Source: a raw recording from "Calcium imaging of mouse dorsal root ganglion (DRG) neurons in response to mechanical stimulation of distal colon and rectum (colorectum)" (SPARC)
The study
The authors keep mouse colorectum, spinal nerves and DRGs connected ex vivo in 32–34°C Krebs solution, stimulate the colorectum mechanically and then chemically, and image whole ganglia to find which neurons respond and where they lie.

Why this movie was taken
It is one of many recordings across ganglia and stimuli. This is the T13 DRG of a male, 23.8 weeks, saline group. The stimulus, read from the file name, is probably graded distension (15 to 60 mmHg); onset times are not recorded. VGLUT2 sensory neurons express GCaMP6f, brighter when calcium rises; only a small share of them serve the colon. Top: widefield fluorescence, reduced in size. Bottom: the same field, aligned, showing each spot's rise over its baseline relative to its surroundings (black none, white 5%), lightly smoothed; it hides field-wide changes, and focus shifts, movement or debris can light it up. Rings or crescents when tissue shifts are probably dust. 175 frames cover 0 to 34.8 s, one in 12 of 2100 kept, so brief events can be missed. Scale is not recorded, and the record's frame rate does not fit this file, so treat times cautiously.

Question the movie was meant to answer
Do any neurons in this ganglion change their calcium signal during the recording, and if so which, when and how?

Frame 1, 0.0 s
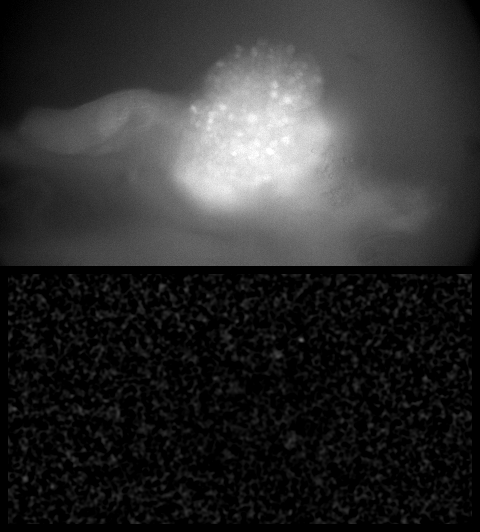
This ganglion houses the cell bodies of sensory neurons whose single axon splits, one branch running to peripheral tissue and the other to the spinal cord. Dozens of round somata stand out, especially in its upper half, while the denser lower part blurs into a glow from out-of-focus cells and fibres. The pale, curving band joining one side is probably nerve or root carrying their axons.

In colonic afferents, stretch of the gut wall opens mechanically gated channels in the endings. If this triggers spikes, they travel up the axon and invade the soma, where voltage-gated channels admit calcium and GCaMP6f brightens. In a similar colorectum and ganglion preparation, each spike gave its own GCaMP6f transient up to about 4 per second, and faster firing merged into a plateau (PMC6513768), so a soma can report firing that began far away. Graded distension, if that is the stimulus, would test which few neurons are recruited and whether they fire briefly or throughout.

The ganglion now looks nearly quiet. Its bright somata probably differ in GCaMP expression, resting calcium or depth, since brightness alone does not mean firing. The change map shows mostly noise, with one faint compact speck on the upper flank and a fainter one near it in the upper half; a single frame cannot establish either as a neuronal response.

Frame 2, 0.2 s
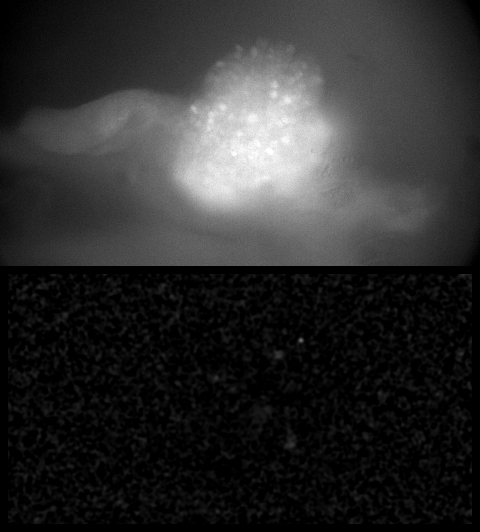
Most of the ganglion remains quiet, but a few spots within it may hold slightly raised calcium. The compact speck on the upper flank persists at the same place, about 2% above its resting level, which makes single-frame noise less likely. Fainter patches nearby in the upper half and in the lower half stand out mainly because the surrounding flicker has dropped.

No new onset is visible. If the flank speck is a soma, its calcium was already above baseline when recording began, perhaps from ongoing firing or slow clearance after earlier spikes. Its persistence over 0.2 s does not separate these, because a GCaMP6f transient can outlast that interval. The broader patches could be out-of-focus cells. With stimulus timing unknown, none of this can be assigned to colonic stretch.

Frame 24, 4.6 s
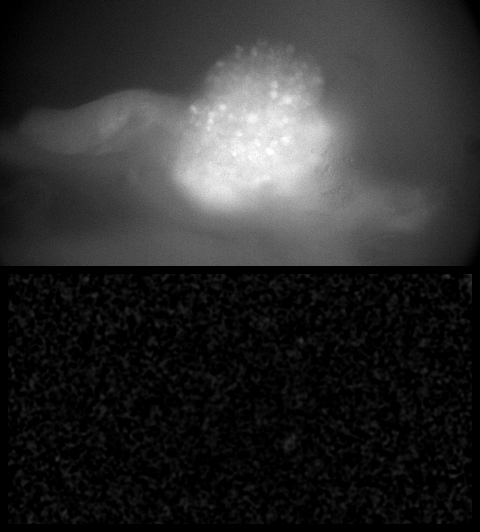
One neuron in the upper half of the ganglion probably fired two bursts. Its site, among the faint patches at 0.2 s, was near background at 1.0 to 1.4 s, jumped to a first peak near 1.8 s, about 5% above rest, and fell back only partly. From about 2.2 s it climbed again over roughly a second to about 9% at 3.2 s, had largely fallen by 3.8 s and was gone by 4.6 s. A climb in steps and a fall over about a second fit spikes whose calcium sums in the soma, followed by clearance.

The compact flank speck faded to about 1.0 s, then brightened again at about 1.8 to 2.0 s, slightly above its starting level, before fading slowly. This small second transient supports a real neuron. It overlaps the upper-half cell's first burst, but only that cell goes on to the larger second one, and the tissue did not measurably move. The two broad lower patches behave differently: the higher fades away after about 3.5 s, while the lower persists; they may be deeper, out-of-focus cells. Most somata show no detectable rise. Without a known onset, the bursts could be spontaneous or evoked by stretch.

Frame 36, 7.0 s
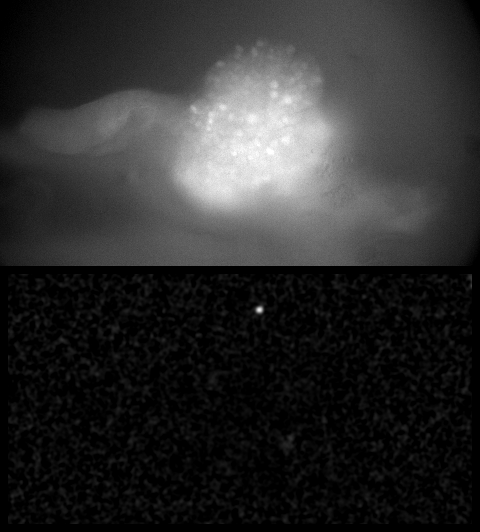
A neuron at the ganglion's outer, upper edge has probably just fired. Its site was indistinguishable from background through 6.6 s, had risen clearly by 6.8 s and stood near the top of the 5% scale by 7.0 s, so calcium rose within about 0.4 s. The signal is compact, round and isolated, and it lines up with a soma that was barely visible beforehand. That fits spikes invading one cell body and opening its voltage-gated calcium channels; a general tissue movement should have disturbed neighbouring somata too. The cell's own rise is larger than the map suggests, already about 12% above its surroundings in the widefield view. Two bright frames give no decay, so passing debris is not fully excluded, and a single spike cannot be told from a short burst.

The lower of the broad patches still shows faintly without a clear onset, and the other somata show no detectable rise. Such sparse activity would suit recruitment of a few colonic afferents, but spontaneous firing would look the same.

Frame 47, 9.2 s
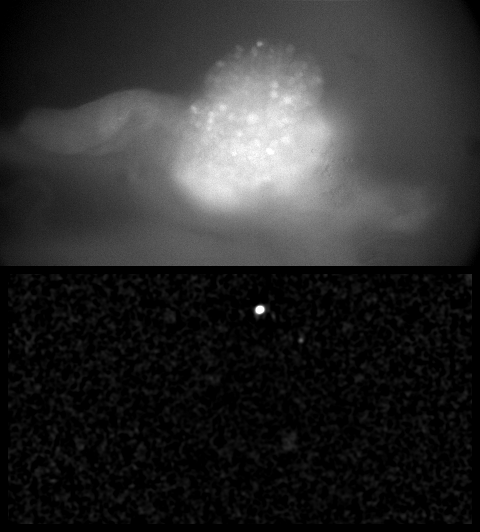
The neuron at the ganglion's upper edge is probably firing in repeated volleys. Its signal passed the 5% ceiling of the map by about 7.4 s and stays there, but the soma's own widefield brightness shows what the ceiling hides: it climbs to about 23% above rest near 7.8 to 8.0 s, dips to about 14% at 8.4 s, then surges to nearly 40% by 9.2 s. A dip followed by a larger rise fits fresh spikes arriving before pumps and buffers have removed the earlier calcium. The fixed position on a soma makes the passing debris I allowed for at 7.0 s unlikely.

The weaker flank neuron, the same cell whose calcium was raised when the recording began and again near 1.8 s, probably fired again. Its site was near background at 8.0 s, rose by 8.2 to 8.4 s to about 4% at 8.6 s, and is dimmer at 9.2 s, fitting a few spikes or a deeper cell. Staggered activity could reflect different stretch thresholds as pressure rises, or independent spontaneous firing. The lower broad patch persists faintly without a sharp onset, so its origin stays unclear.

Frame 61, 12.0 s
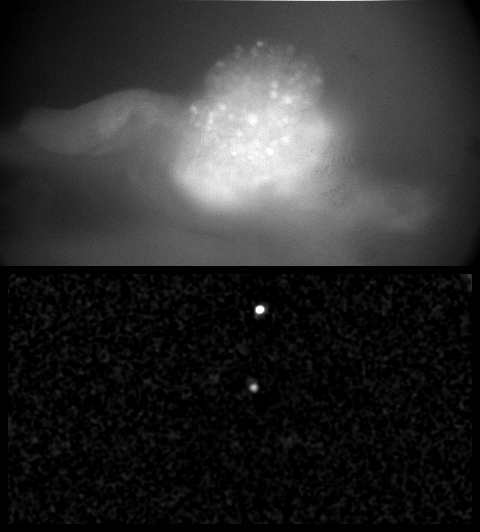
A third neuron, deep within the body of the ganglion, has probably started firing while the upper-edge neuron stays active. Its site was at background through 10.4 s, rose from about 10.8 s to about 6% above rest by 11.2 s, sagged slightly to 11.8 s and is rising again at 12.0 s. A quick rise followed by a sag and a new climb fits a first volley and then further spikes. The signal is compact and sits on a bright soma; the somata did not measurably move, and other bright cells did not change with it.

The upper-edge neuron remains above the map's ceiling about 5 s after onset, but its calcium is not steady. In the widefield view its soma peaks at about 45% above rest near 10.0 s, falls to about 20% at 11.0 s, and surges again to about 40% at 11.6 s. Calcium entry therefore comes in separate volleys about 1.5 s apart, with clearance between them. The weaker flank neuron faded to background by about 11.0 s, consistent with a brief burst. Sustained and transient firing are both known in colonic afferents under distension, but the stimulus timing is unknown here. The lower broad patch only flickers.

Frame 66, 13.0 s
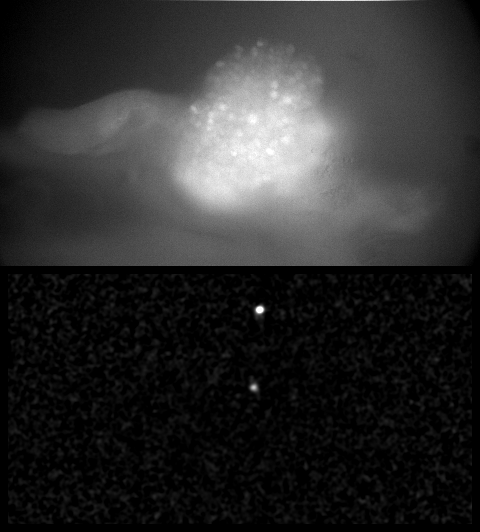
The deep neuron probably received another volley and is now clearing it. Its calcium climbed from 12.0 s to a peak of about 7% above rest near 12.4 s, held to about 12.6 s, then fell to about 5.5% by 13.0 s. This second climb builds on calcium left from its start at 10.8 s, as expected when spikes add calcium faster than pumps and buffers remove it. Somata elsewhere keep their sharpness over this interval, so a focus change does not explain the fall.

The upper-edge neuron is still above the map's ceiling about 6 s after onset, but its soma drops from about 31% above rest at 12.0 s to about 14% at 12.6 s, then rebounds to over 20% by 12.8 s. Another volley has therefore probably arrived, smaller than those near 10.0 and 11.6 s, perhaps as the ending adapts or the stretch eases. The flank neuron stays silent, and no new neuron has joined.

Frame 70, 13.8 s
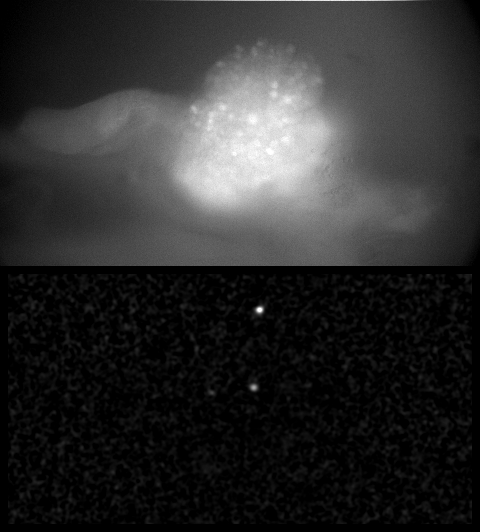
The upper-edge neuron is probably slowing its firing. Its soma, about 24% above rest at 13.2 s after its latest volley, falls steadily to about 12% by 13.8 s, while its signal in the map contracts to a small saturated core. Calcium removal therefore outpaces entry. The run of successively smaller peaks suits spiking that tapers through adaptation or falling stretch, though a longer gap between volleys would look the same so far.

The deep neuron dims further to about 13.6 s, then turns upward at 13.8 s while still well above background. A few more spikes may be starting.

A faint, compact spot also emerges from about 13.2 s, peaks near 13.6 s at about 2% and persists to 13.8 s beside a cluster of bright somata on the nerve-side flank. It is probably a weakly active neuron, because the cluster did not measurably move and its other cells did not brighten.

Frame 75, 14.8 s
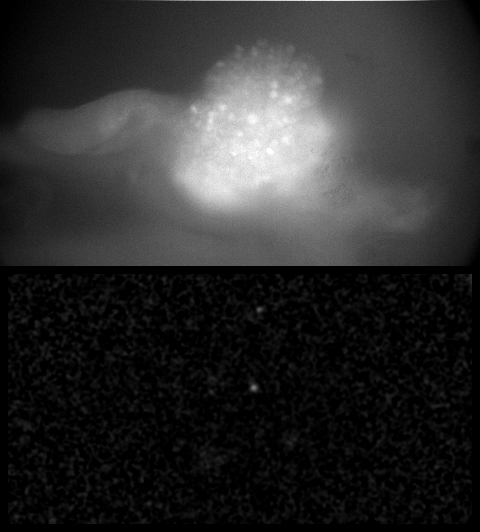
The upper-edge neuron has probably stopped firing, or nearly so, after about 7 s of raised calcium. Its soma falls from about 12% above rest at 13.8 s to about 4% by 14.6 s, leaving only a faint remnant in the map at 14.8 s. A fall this fast, without the rebounds seen between its earlier volleys, fits pumps and buffers clearing calcium with little new entry. Falling gut pressure, adaptation or the end of a spontaneous burst could each explain it. The somata along this edge stay equally sharp, so defocus does not account for the loss.

The deep neuron surges again at about 14.0 s, back to about 7%, as high as its peak near 12.4 s, and then declines to under 4% by 14.8 s. It therefore fired a fresh volley just as the upper-edge cell fell silent, so the two follow separate time courses.

The nerve-side spot fades by 14.2 s and returns only weakly near 14.6 s, which would suit a cell that fired once or a few times near 13.6 s. A broad patch has meanwhile appeared low on the nerve side, a different place from the two broad patches at the start; it rose without a sharp onset and may be a deeper cell out of focus or slow baseline drift.

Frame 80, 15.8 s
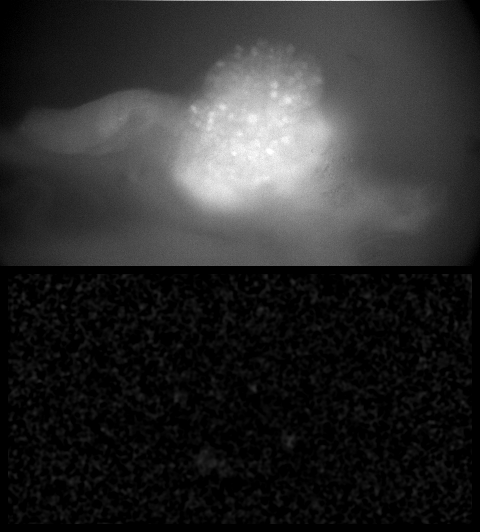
Both active neurons have now returned almost to resting calcium, so the ganglion is close to quiet again. The upper-edge neuron is down to about 2% above rest by 15.4 s and lingers as a faint trace to 15.8 s, supporting the end of its spike train. The deep neuron fades steadily from 14.8 s to under 2% at 15.8 s, without another rebound. A smooth fall over about a second fits pumps and buffers clearing calcium with little new entry, so any late spikes have probably stopped.

The deep neuron's signal lasted about 5 s, against nearly 9 s at the upper edge. Their different onsets but close endings could reflect a shared fall in gut stretch, though two independent runs ending by chance would look the same. The nerve-side spot stays faint near 15.4 s and cannot be told from noise.

The broad patch low on the nerve side strengthens to about 15.2 s. Focus has not changed, so an out-of-focus neuron is possible, but without a sharp onset it cannot be called a neuronal response.

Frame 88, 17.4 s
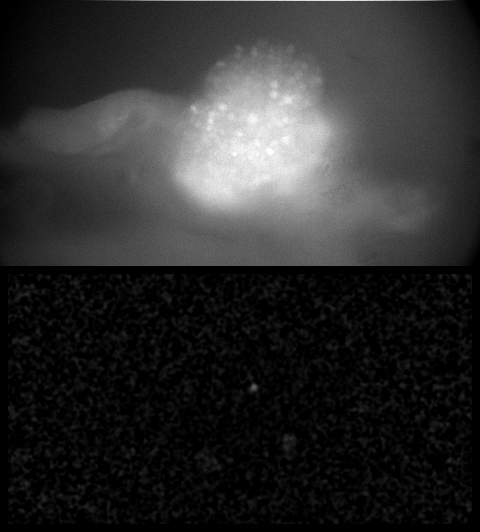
The deep neuron has probably fired again after a short pause. The faint trace left at 15.8 s sank to about 1% by 16.6 to 16.8 s, so its calcium had returned close to rest. At 17.0 s the same bright soma began to brighten, reached about 4% at 17.2 s and held a moderate level to 17.4 s, below the earlier peaks. This rise over about 0.4 s suggests a spike or brief volley reopening the soma's calcium channels. A small tissue shift could brighten such a bright cell, but none is measurable, and comparable somata nearby did not light up with it.

The upper-edge neuron's last trace has gone, so the deep cell now acts alone. This weakens my suggestion that a shared fall in stretch ended both runs, though unequal thresholds could still explain it, as could spontaneous firing. The broad lower patches remain faint, without a sharp onset.

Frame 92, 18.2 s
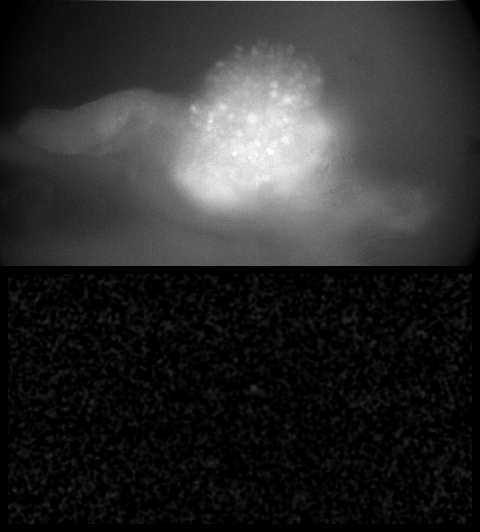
The deep neuron is clearing the calcium from its second, smaller response. Its signal, highest at 17.2 s, dims steadily through 17.4, 17.6 and 17.8 s to a faint trace by 18.2 s. With no rebound along the way, a rapid onset followed by decline over about a second best fits one spike or a brief volley, after which pumps and buffers remove the calcium with little new entry. This contrasts with the cell's first response, which was rebuilt by at least two later volleys and lasted about 5 s, and suggests that far fewer spikes arrived this time. The upper-edge neuron stays silent.

The two broad lower patches weaken over the same interval. Somata keep their sharpness and position, so a focus or tissue shift is unlikely to explain this, or to have hastened the deep neuron's decay; slow signals from deeper, out-of-focus cells or baseline drift remain possible.

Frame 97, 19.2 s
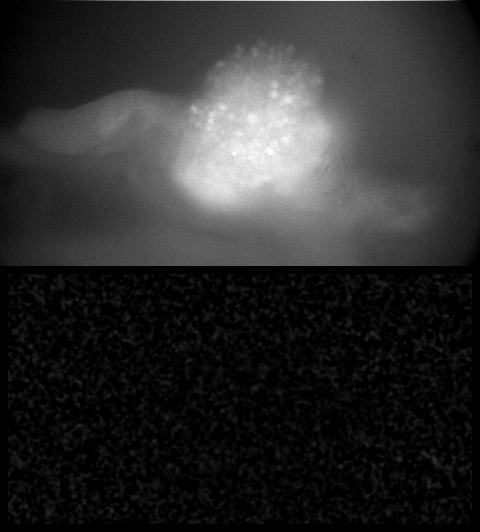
The deep neuron has finished clearing the calcium from its second response, and the ganglion is quiet again. Its trace is still just visible at 18.4 s, barely above noise at 18.6 s, and lost from 18.8 s onward with no rebound. The whole event, from onset near 17.0 s to near baseline, therefore lasted about 1.6 s. That supports one spike or a brief volley followed by removal through pumps and buffers, and argues against continued firing.

The upper-edge and flank neurons stay silent, and no other soma rises above the flicker, although many remain bright in the widefield view, so that brightness is not a sign of firing. Very weak or deep responses could still go undetected. The pause could mean that any stretch has eased or that the afferents have adapted, but a gap between spontaneous bursts would look the same.

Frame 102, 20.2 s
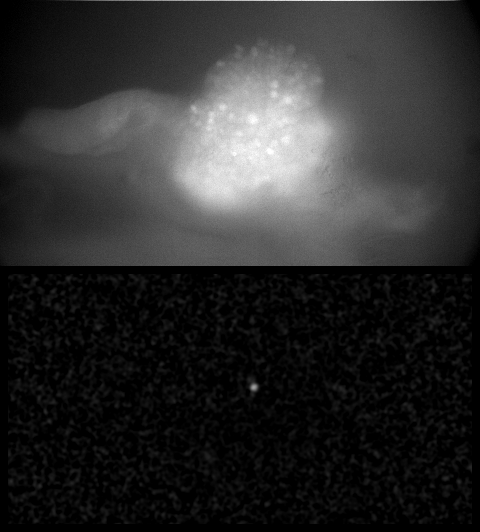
The deep neuron is probably firing for a third time, again alone. Its site is at background at 19.4 s, barely raised at 19.6 s, then brightens in each frame to a compact signal by 20.2 s, with no sign yet of a peak. This stepwise climb over about 0.6 s resembles the start of the cell's first response more than the abrupt second one, and fits calcium from successive spikes adding up faster than pumps and buffers remove it. The signal sits on one bright soma while comparable cells nearby stay dark, so a tissue shift is an unlikely cause.

The silence I noted at 19.2 s was therefore only a pause of less than a second. Such repeated activity could follow renewed gut stretch or contraction, or be intrinsic bursting; without pressure timing these cannot be separated. The upper-edge and flank neurons remain silent, which argues against a stimulus strong enough to recruit all three.

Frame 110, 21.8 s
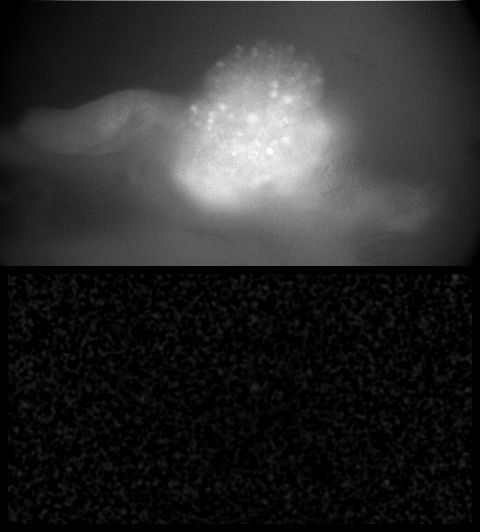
The deep neuron has ended its third burst and is clearing the calcium it took in. Its signal stops climbing at 20.2 to 20.4 s, below the map's ceiling, then falls through 20.8 s, dims only slightly more by 21.2 s, and is barely above noise at 21.8 s. The short climb and longer decline fit a few closely spaced spikes, with pumps and buffers then taking over. The slower stretch around 21.0 to 21.2 s could hide a late spike, but there is no clear rebound.

This response lasted about 2 s, closer to the second (about 1.5 s) than to the first (nearly 5 s). The cell therefore now fires in brief bouts, as an adapting afferent near threshold or an intrinsically bursting neuron might.

The upper-edge and flank neurons stay silent. Their silence is weaker evidence against a strong stimulus than I suggested at 20.2 s, because they could have adapted after firing earlier.

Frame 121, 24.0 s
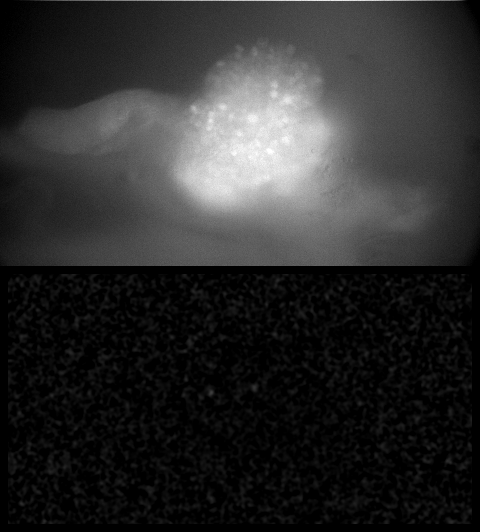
The deep neuron has probably fired a fourth time. Its site is barely above noise at 22.2 s, rises at 22.6 s, is strongest at about 22.8 to 23.2 s, then fades through 23.6 s to a faint remnant at 24.0 s. This response stays well below the map's ceiling, so a few spikes, followed by calcium clearance through pumps and buffers, would explain it. Its last three bouts began about 3 s apart, which could reflect rhythmic gut contraction or intrinsic bursting.

Two other cells probably fired weakly too. The upper-half neuron that burst near 1.8 and 3.2 s brightens again by about 2% at 22.6 to 22.8 s and is back at background by 23.2 s, fitting one spike or a few, nearly in step with the deep cell. The nerve-side neuron seen at 13.2 to 14.0 s rises again from 23.4 s, reaches a similar height near 23.8 s and persists at 24.0 s. Each signal is compact and falls on exactly its earlier site, and the ganglion does not measurably move or blur, so a tissue shift is an unlikely cause. The upper-edge neuron stays silent.

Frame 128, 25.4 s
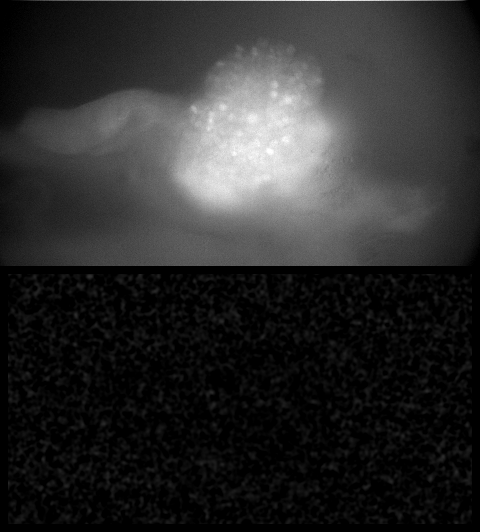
The ganglion goes quiet again as its last two raised signals clear. The deep neuron's remnant from its fourth bout is faint at 24.2 s, barely above noise at 24.4 s and absent from about 24.8 s, with no rebound, so pumps and buffers have probably returned its calcium to near rest. If its roughly 3 s rhythm is real, another bout would be due about now, but none has begun by 25.4 s.

The nerve-side spot holds through 24.2 s, weakens by 24.4 s and is gone by 24.8 s. It lasted about 1 s, stayed compact and lies on a bright soma that did not measurably move, so one spike or a brief volley in that cell is the best reading. Its rise was under 2%, so it stays less certain than the deep cell. By 25.4 s the same spot is faintly above the flicker again, too weakly to judge yet.

The upper-edge and flank neurons stay silent, and no other soma stands out from the flicker.

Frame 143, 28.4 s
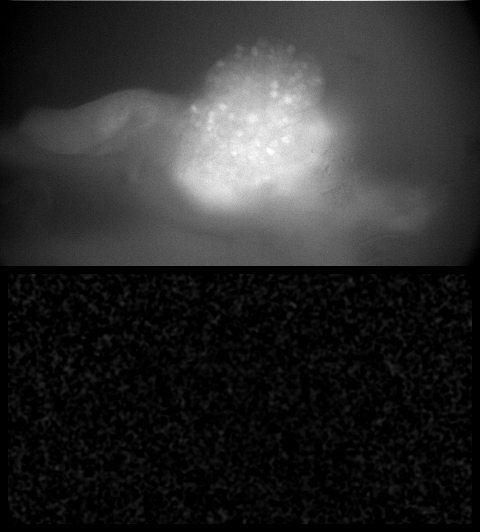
The nerve-side neuron has probably fired once more while the deep neuron stays silent. Its spot, faint at 25.4 s, peaks at 26.0 s at about the height of its response near 23.8 s, and fades by 26.6 s. The same compact place, a similar size and a rise and fall over about a second fit another spike or brief volley in that cell. Inactive somata do not show such a sustained rise, and the cluster did not measurably move, so noise or a shift is less likely.

The deep neuron has broken the roughly 3 s rhythm I described at 24.0 s. Its last onset was near 22.6 s, yet its site does not rise above the flicker from 25.4 to 28.4 s. Bouts like its earlier ones, lasting about 1.5 to 2 s, should have been detectable, so a regular gut contraction or intrinsic pacemaker driving every bout now looks less likely. Its shrinking drive could reflect adaptation or easing stretch, but irregular spontaneous firing could pause in the same way. The upper-edge and flank neurons remain silent.

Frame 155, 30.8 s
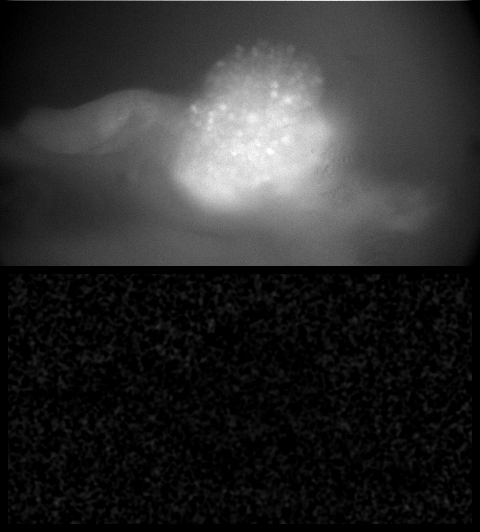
The ganglion remains at rest: no soma raises its calcium above the flicker from 28.4 to 30.8 s, and the sites of the deep, upper-edge, flank and nerve-side cells all stay dark. The deep neuron has now been silent for about 6 s since its fourth bout cleared, roughly twice its earlier spacing, which further weakens the idea of a steady 3 s rhythm. Its somatic calcium has probably settled where slow leak and removal balance, with few or no spikes arriving.

The bright somata keep their widefield glow throughout, so the silence is not explained by lost focus or a failing indicator signal. Eased stretch, adapted endings or a chance lull in spontaneous firing would each leave the ganglion this quiet. Weak single spikes, or events in cells buried deep in the glow, could still escape detection.

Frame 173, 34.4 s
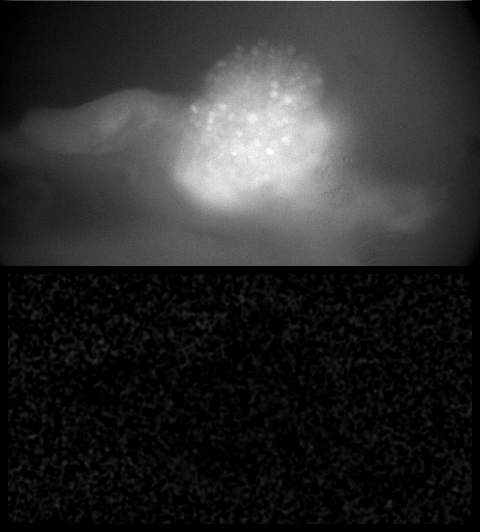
The deep neuron probably gives one last, very small response after about 9 s of quiet. Its site is at background through 33.2 s, rises at 33.4 s, holds about 1% above rest at 33.6 to 34.0 s, and is fading into the flicker by 34.4 s. The signal is the weakest of its series, but it falls on exactly the same soma, shows in both the map and the widefield view for several frames, and has no match among inactive somata. One spike would be enough to explain it. No other soma rises, and the bright cells keep their widefield glow.

The deep cell's five bouts therefore began near 10.8, 17.0, 19.6, 22.6 and 33.4 s, so the roughly 3 s rhythm I proposed at 24.0 s described only the middle ones and was never well supported.

Clear calcium responses came from very few cells: one long run of volleys at the upper edge, repeated bouts in the deep neuron, bursts in the upper-half cell, and small transients in the flank and nerve-side cells. This sparse activity would suit a few colonic afferents recruited by stretch and then adapting or being unloaded. Without pressure timing, irregular spontaneous firing remains possible, and the silent majority may simply serve other tissues.

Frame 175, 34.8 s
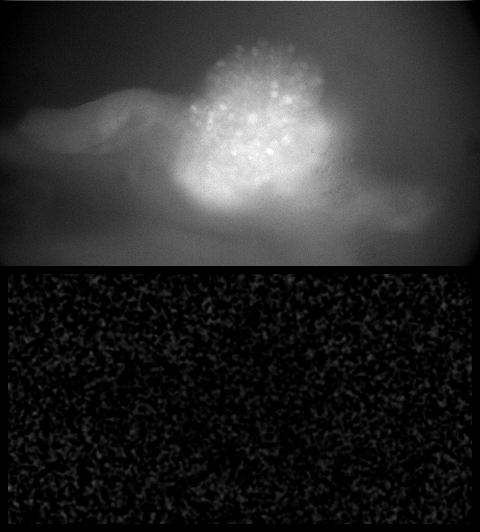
The ganglion ends the recording at rest. The deep neuron's small late response has cleared to background by 34.6 to 34.8 s, and no other soma raises its calcium. The flicker strengthens slightly in the last frame, but it does so across the whole field, including areas without tissue, so it is noise and not a late wave of firing. The sites of the upper-edge, upper-half and flank neurons stay dark, and the somata keep their widefield glow.

The deep neuron's single small event since its fourth bout, and the upper-edge cell's silence since about 16 s, mean that few or no spikes are reaching these somata, so calcium probably sits where slow leak and removal balance. Whether their endings adapted, the gut wall was unloaded or spontaneous firing simply lapsed cannot be decided without a pressure record.

